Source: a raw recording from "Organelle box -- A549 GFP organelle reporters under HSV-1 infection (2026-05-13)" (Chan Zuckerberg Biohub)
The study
Live A549 human lung adenocarcinoma cells, each well carrying one of eight GFP-tagged organelle markers, are left uninfected or infected with mCherry-tagged herpes simplex virus 1 at MOI 3 and imaged by spinning-disk confocal every 3 h. The collection pairs organelle reporters with label-free phase, DNA and virus signals.

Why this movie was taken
It is one field of the uninfected control (well A5; 8 fields filmed) for the RPL36 marker, to compare with infected fields in well B5. Four panels show the same field: top left, GFP-RPL36 (ribosome marker), the archive's maximum projection, which may not span the cells' whole depth; top right, phase reconstructed from brightfield, one plane; bottom left, the mCherry channel used for the virus, one plane; bottom right, Hoechst (DNA), one plane. There are 8 frames, at 0 to 21 h after virus was added to the infected wells; no virus is expected here. Scale 0.352 µm per pixel. Fluorescence is shown at fixed contrast with gamma 0.7, and the brightest parts can saturate. Bleaching, drift and focus are uncorrected. Cells can move, divide or detach unseen between frames. Fields of one well may overlap and are not independent replicates.

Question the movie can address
In uninfected cells, what happens, if anything, to the RPL36 signal, the nuclei, and cell number and shape over 21 h?

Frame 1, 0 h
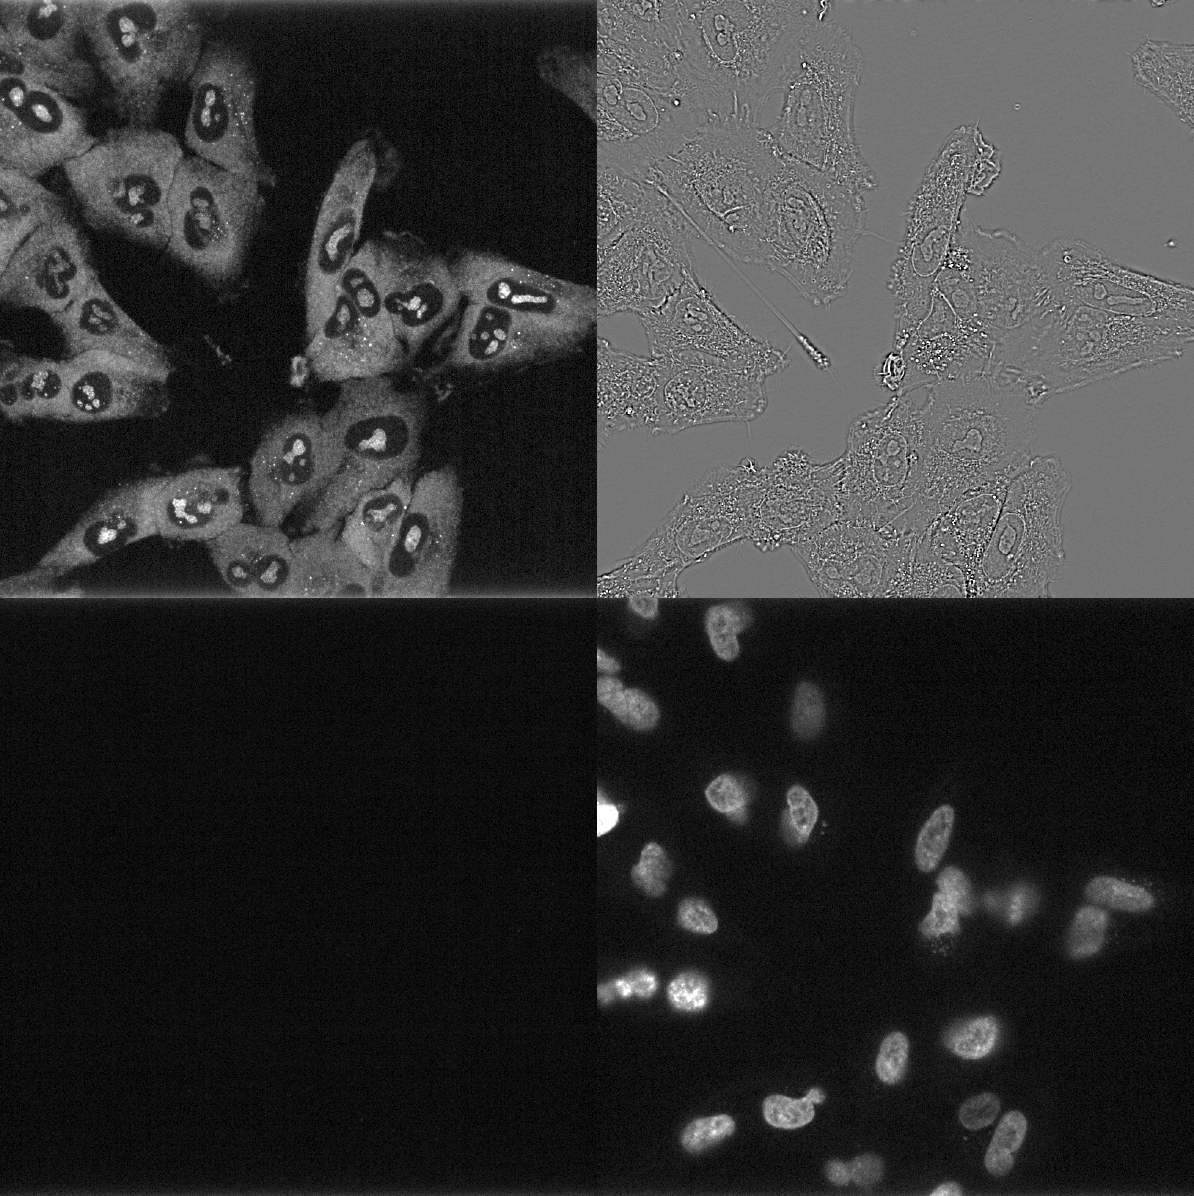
These A549 cells are making ribosomes, and GFP-RPL36 marks both ends of that pathway. RPL36 is a protein of the large (60S) subunit. From other work, such proteins are made in the cytoplasm, imported into the nucleus and assembled onto rRNA in nucleoli, and the pre-60S particles then leave through nuclear pores to mature and translate. The steady state here fits that cycle: RPL36 is concentrated in lobed or multiple nucleoli, sparse in the surrounding nucleoplasm and abundant throughout the cytoplasm, where ribosomes work. Small bright cytoplasmic puncta in some cells could be tagged-protein aggregates or lysosomal material.

HSV-1 is known to reorganise the nucleus and disturb nucleoli, so this uninfected field shows what growth, movement and imaging do on their own. The virus channel is dark, as expected.

The cells are interphase-like, flat and spread, in loose islands with open space for migration and division; one has left a long, thin process, probably a retraction tail. Nuclei vary in shape, and one carries a bud, plausible in this aneuploid cancer line. Two have brighter, clumpier chromatin, and a very bright Hoechst body at the field edge could be mitotic or dying. No clear metaphase or anaphase is visible.

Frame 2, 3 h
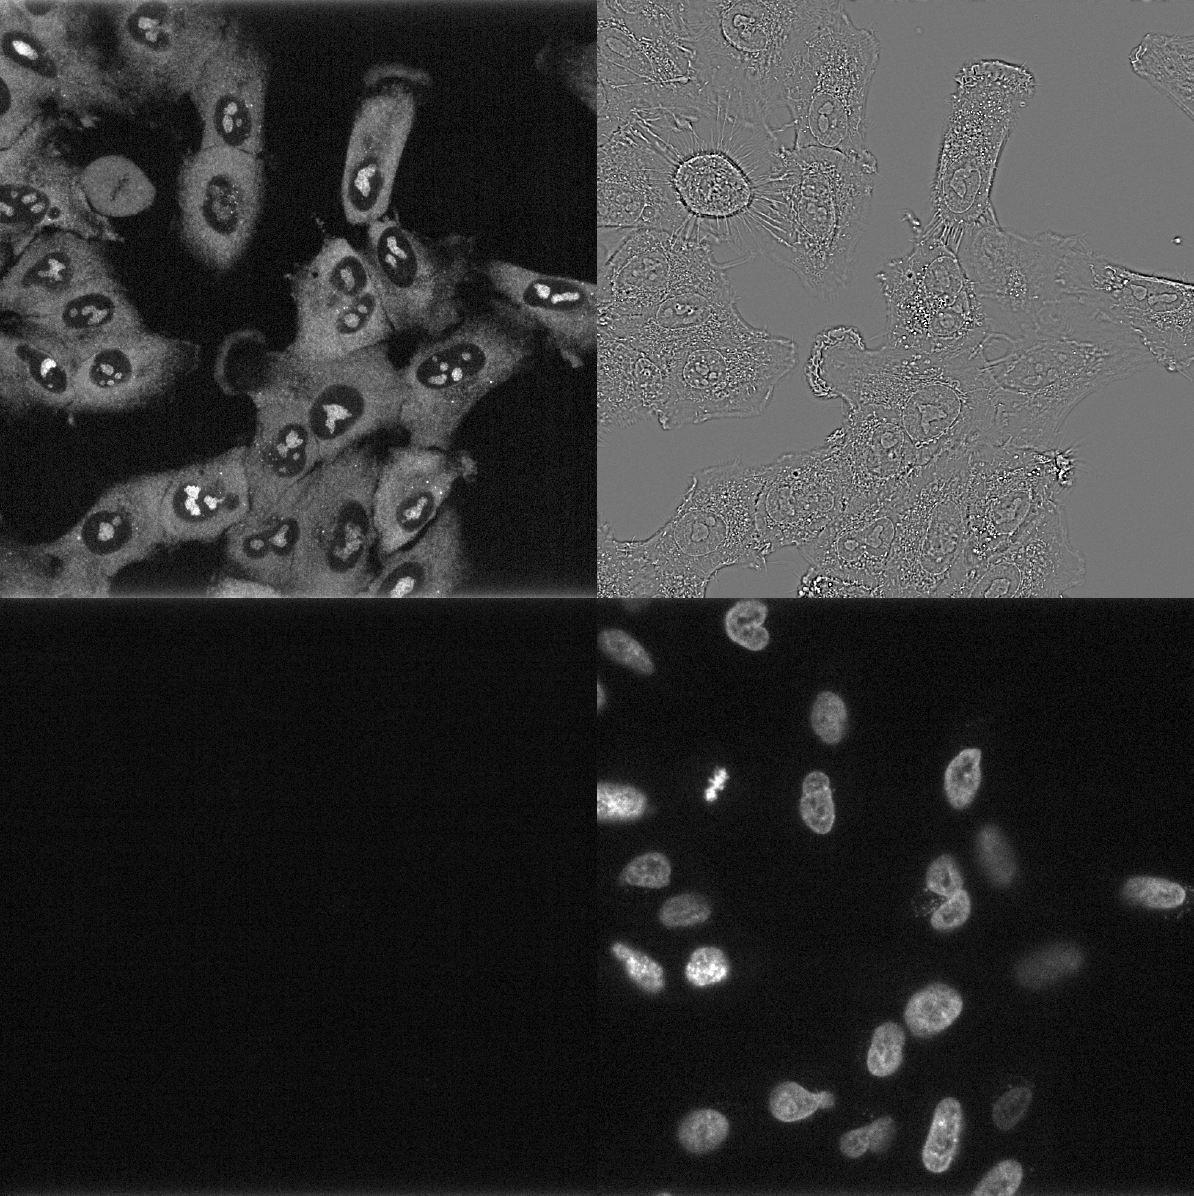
One cell has entered mitosis and is at or near metaphase, so this uninfected population is cycling. Its chromosomes form a compact Hoechst bar, seen edge-on. RPL36 is spread through the rounded cell body, excluded from the bar and without nucleoli, as expected once the nuclear envelope opens. In other cells, CDK1 shuts down rRNA synthesis and nucleoli disassemble at mitosis, while existing ribosomes persist. Retraction fibres still anchor the cell to its former footprint. It is probably the left-hand cell of the earlier adjacent pair.

The other cells are migrating. An elongated cell has advanced behind a broad lamella, trailing fibres at its narrow rear, while the cells below have spread into closer contact. The long thin process is gone, probably retracted.

The budded nucleus and clumpy-chromatin nuclei persist with nucleoli, arguing against imminent division or death there. The bright edge body may likewise be interphase: a bright nucleus with intact nucleoli now lies nearby.

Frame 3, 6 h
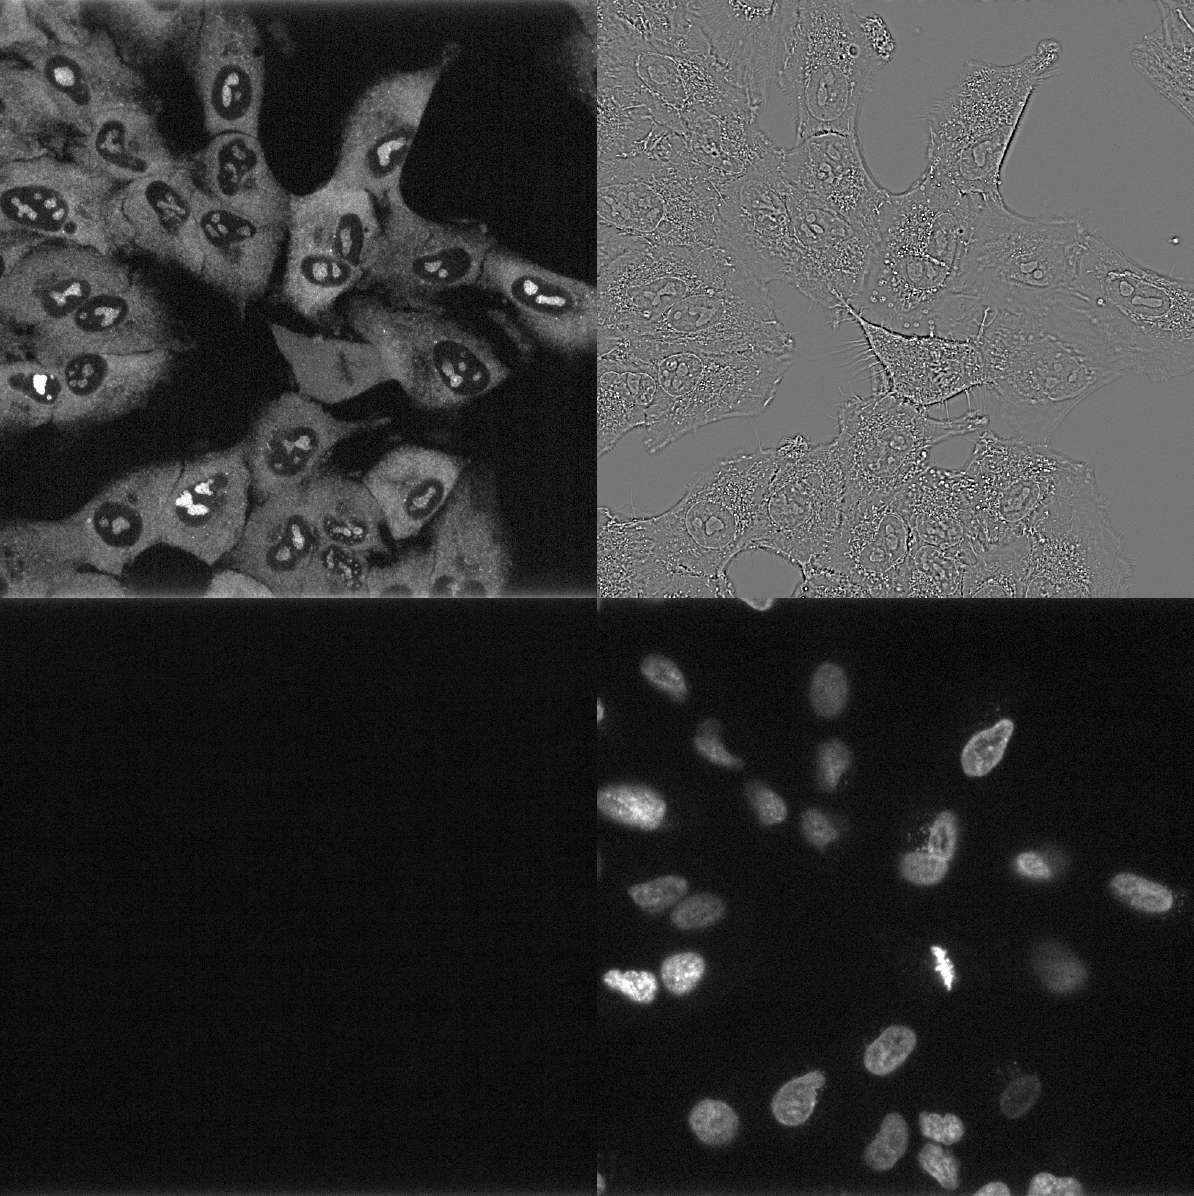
Three divisions have probably been completed since 3 h and a fourth is under way. The metaphase cell and its neighbour with the bilobed nucleus are both gone, and four small nuclei with nucleoli stand in their place. Each is about 180 µm², against about 270 µm² for the neighbour's nucleus at 3 h, and each holds roughly 40% of its Hoechst. The four are therefore best read as two pairs of daughters, the neighbour, whose nucleoli were already dim at 3 h, having divided too; migration leaves the pairing uncertain. In the lower island, one elongated nucleus has been replaced by two small, irregular nuclei side by side, each with a little under half its Hoechst, so that mitosis apparently fell between frames. Their RPL36 forms several small granules, which fits early G1, when rRNA synthesis resumes and nucleolar fragments fuse.

The large central nucleus with one prominent nucleolus was probably in G2. Its cell now has a metaphase-like Hoechst bar and diffuse RPL36 without nucleoli. Unlike the earlier mitotic cell, it remains angular and tethered to its surroundings, so rounding is incomplete.

The elongated cell's broad lamella has narrowed to a thin tip, probably through retraction. Interphase RPL36 remains nucleolar and cytoplasmic, and the virus channel stays dark.

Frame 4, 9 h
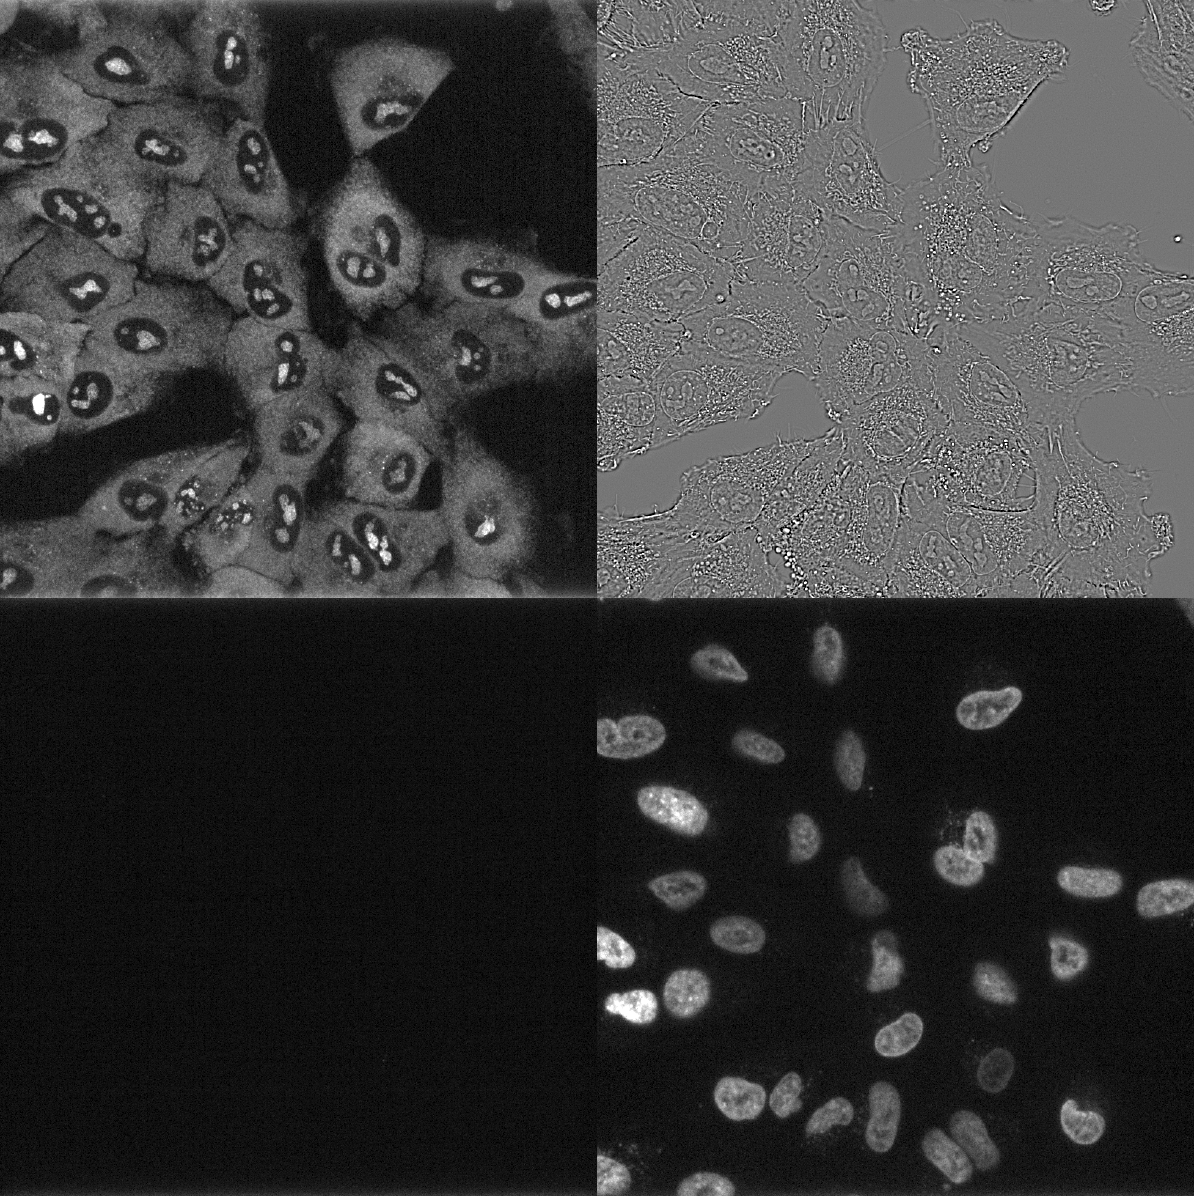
The metaphase seen at 6 h has ended in division and another cell has divided too, so uninfected cells continue to proliferate. Two interphase nuclei flank the metaphase cell's former site, roughly along the expected spindle axis, making them its probable daughters. They already have nucleoli and flat cytoplasm that helps close the gap between islands.

In the lower island, the cell with very bright nucleoli has been replaced by two small, irregular nuclei with scattered RPL36 granules, again fitting early G1. Each carries about half the earlier nucleus's Hoechst. This was the cell whose nucleus bore a bud at 0 and 3 h, so the bud did not prevent division. The likely sister nuclei that looked this way at 6 h are now larger and smoother, with RPL36 in fewer, bigger bodies. This supports the earlier reading that nucleoli fuse and nuclei expand after division.

The upper elongated cell has spread a broad lamella and moved away, leaving only a narrow rear contact. Its former neighbour's two touching nuclei travelled together within one outline, so that cell is probably binucleate. More nuclei are present, partly through division and partly through entry at the edges. No mitotic figure or virus signal is evident.

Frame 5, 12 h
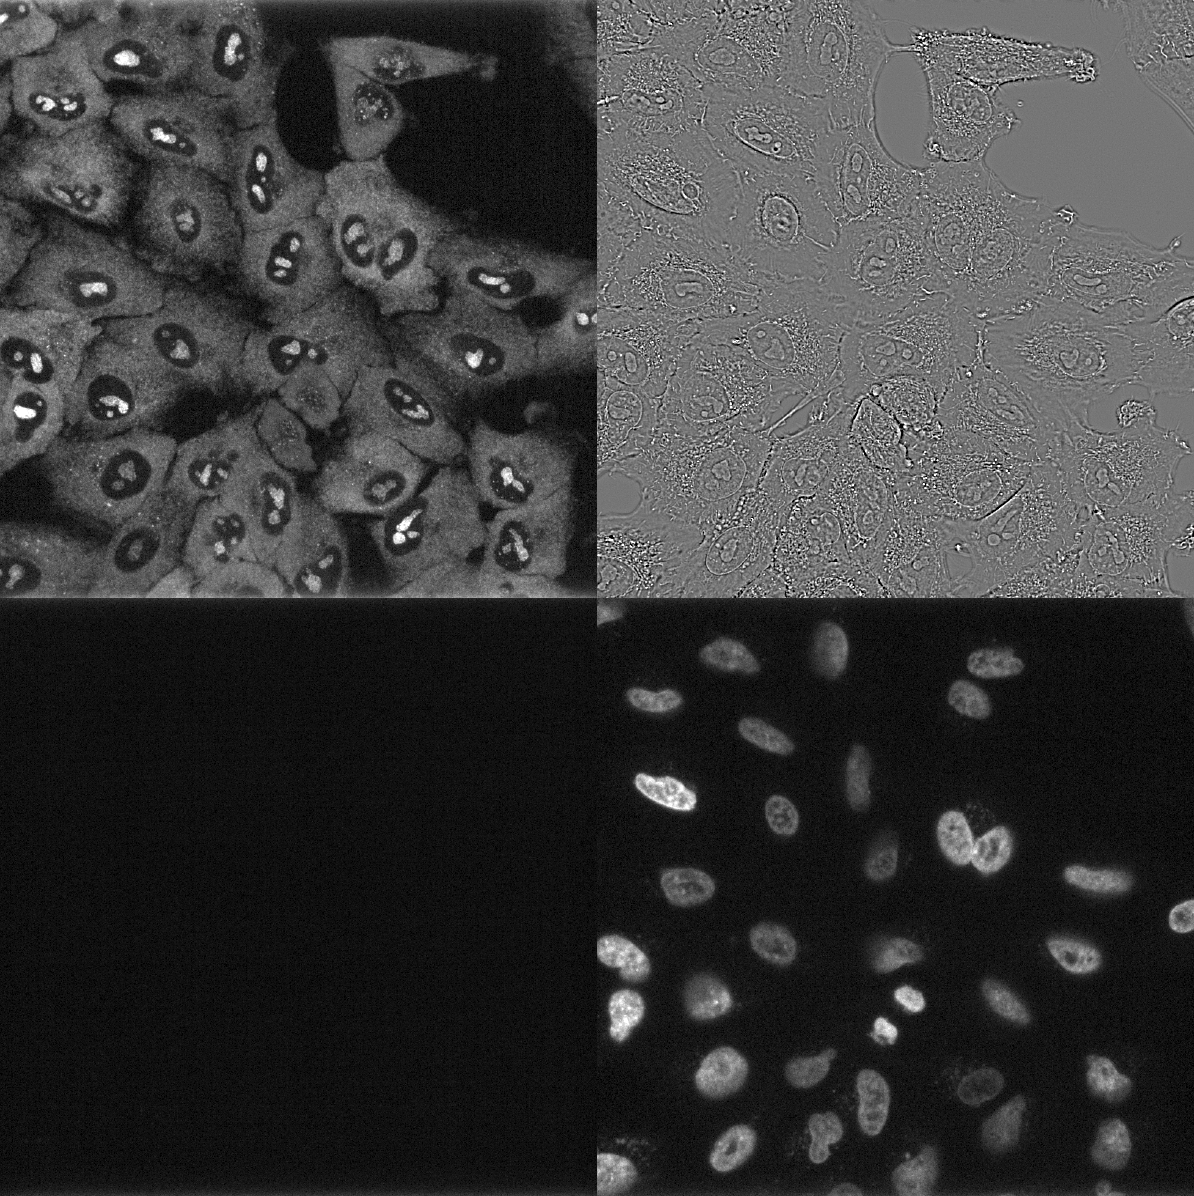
At least two more divisions occurred, caught at different stages of exit from mitosis. In the gap between islands, one nucleus has been replaced by two compact, Hoechst-bright ones of matching DNA signal in small, adjoining cells. RPL36 there is mostly diffuse, with no nucleoli: the patch over the chromatin is only partly darker than the cytoplasm and holds at most fine specks. This fits telophase or very early G1, when nucleolar processing factors only begin to gather on rDNA [PMC5023730] and nuclear import has not rebuilt the interphase pattern. The upper migrating cell has also divided: its daughters still touch, but they have larger nuclei with small RPL36 granules and are already spreading, so they are probably further into G1.

The lower-island sisters that were granular at 9 h now have fewer, larger nucleoli, again consistent with fusion. The paired nuclei still share one outline, strengthening the binucleate reading.

The large bright nucleus near the field edge has become creased and lost about a third of its outline area, while its Hoechst total fell much less. It keeps several nucleoli, so folding or tilting is likelier than prophase. Nucleoplasmic RPL36 rose from about 0.3 to 0.6 of the nearby cytoplasm; overlying cytoplasm in the projection could produce that, though leakage is not excluded. A round body without RPL36 or Hoechst, beside this nucleus since 3 h and probably a vacuole, is pressed against it. Elsewhere, cells have spread to close much of the gap; the virus channel stays dark.

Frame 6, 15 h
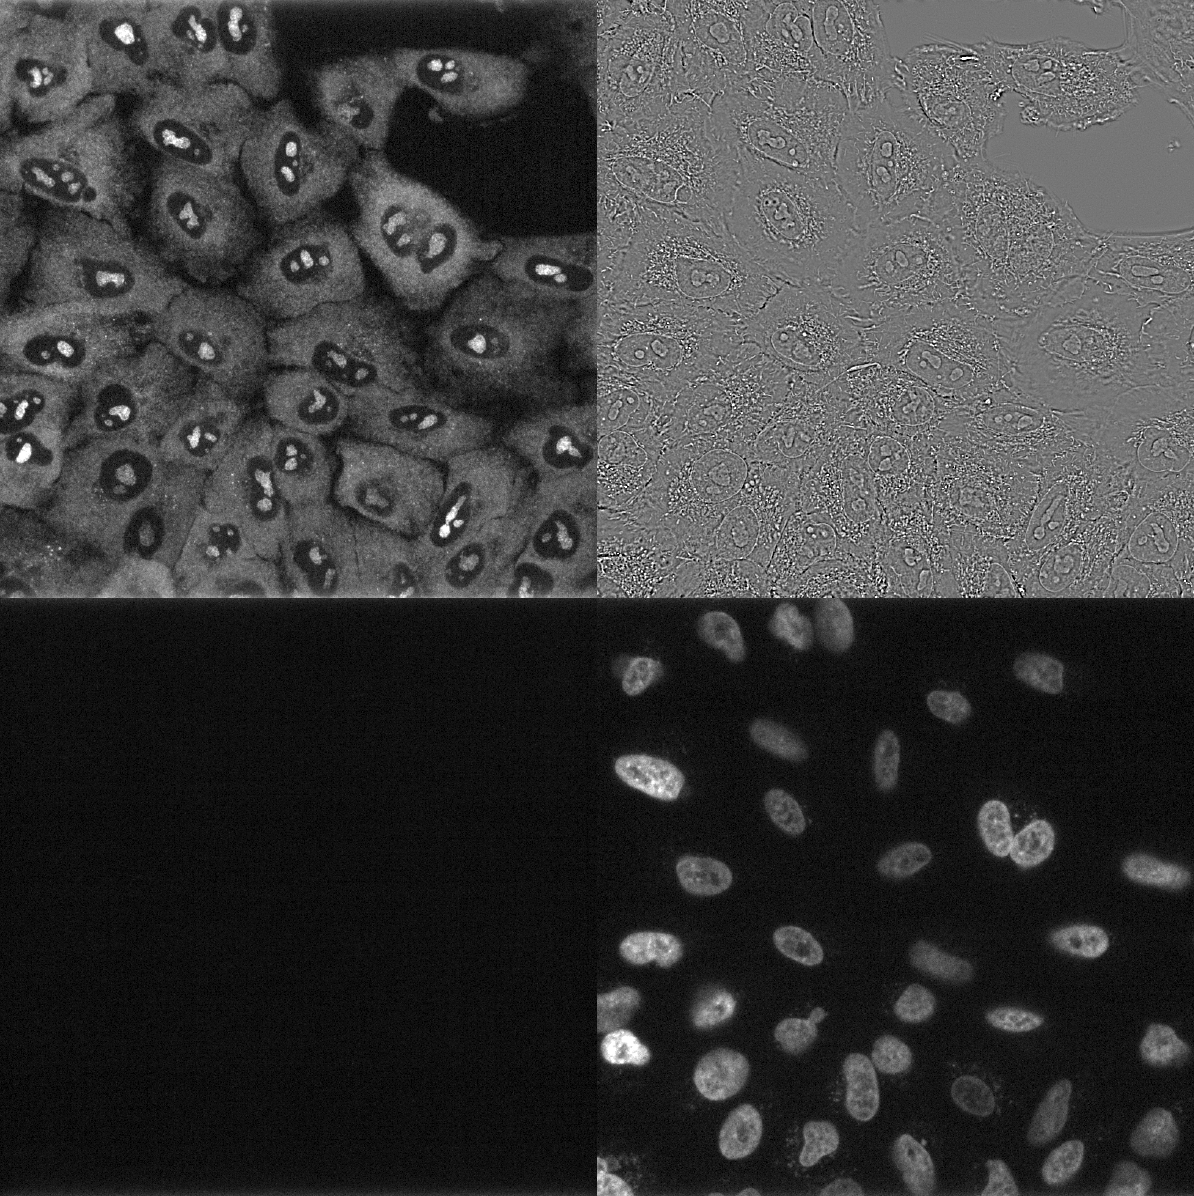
The youngest daughters have rebuilt their nuclei within this interval. The compact pair in the former gap now has larger, rounder, dimmer Hoechst nuclei, with bright nucleoli in RPL36-poor nucleoplasm, and both cells have spread. This supports the telophase or early G1 reading: chromatin has decondensed, import has resumed and ribosome assembly has probably restarted. The upper sisters have drawn apart, and their granular RPL36 has gathered into fewer, larger nucleoli, most clearly in the leading cell.

The creased nucleus has become broad and smooth again, with its nucleoli intact and RPL36 exclusion largely restored. It has not divided, so the crease was a reversible deformation; the round vacuole-like body still lies at its end.

In the lower island, one of the two nuclei born from the budded cell has drawn a tapered end into a necked bud yet keeps its nucleoli, and its sister is notched. Nuclear irregularity therefore runs in this lineage, perhaps through uneven chromosomes or a weak lamina. A nearby nucleus with faint Hoechst, weak nucleoli and modest RPL36 exclusion has looked much the same since the early frames, so it is a stable oddity and not a response. The sheet has filled further, with no obvious mitotic figure; the binucleate cell persists and the virus channel is dark.

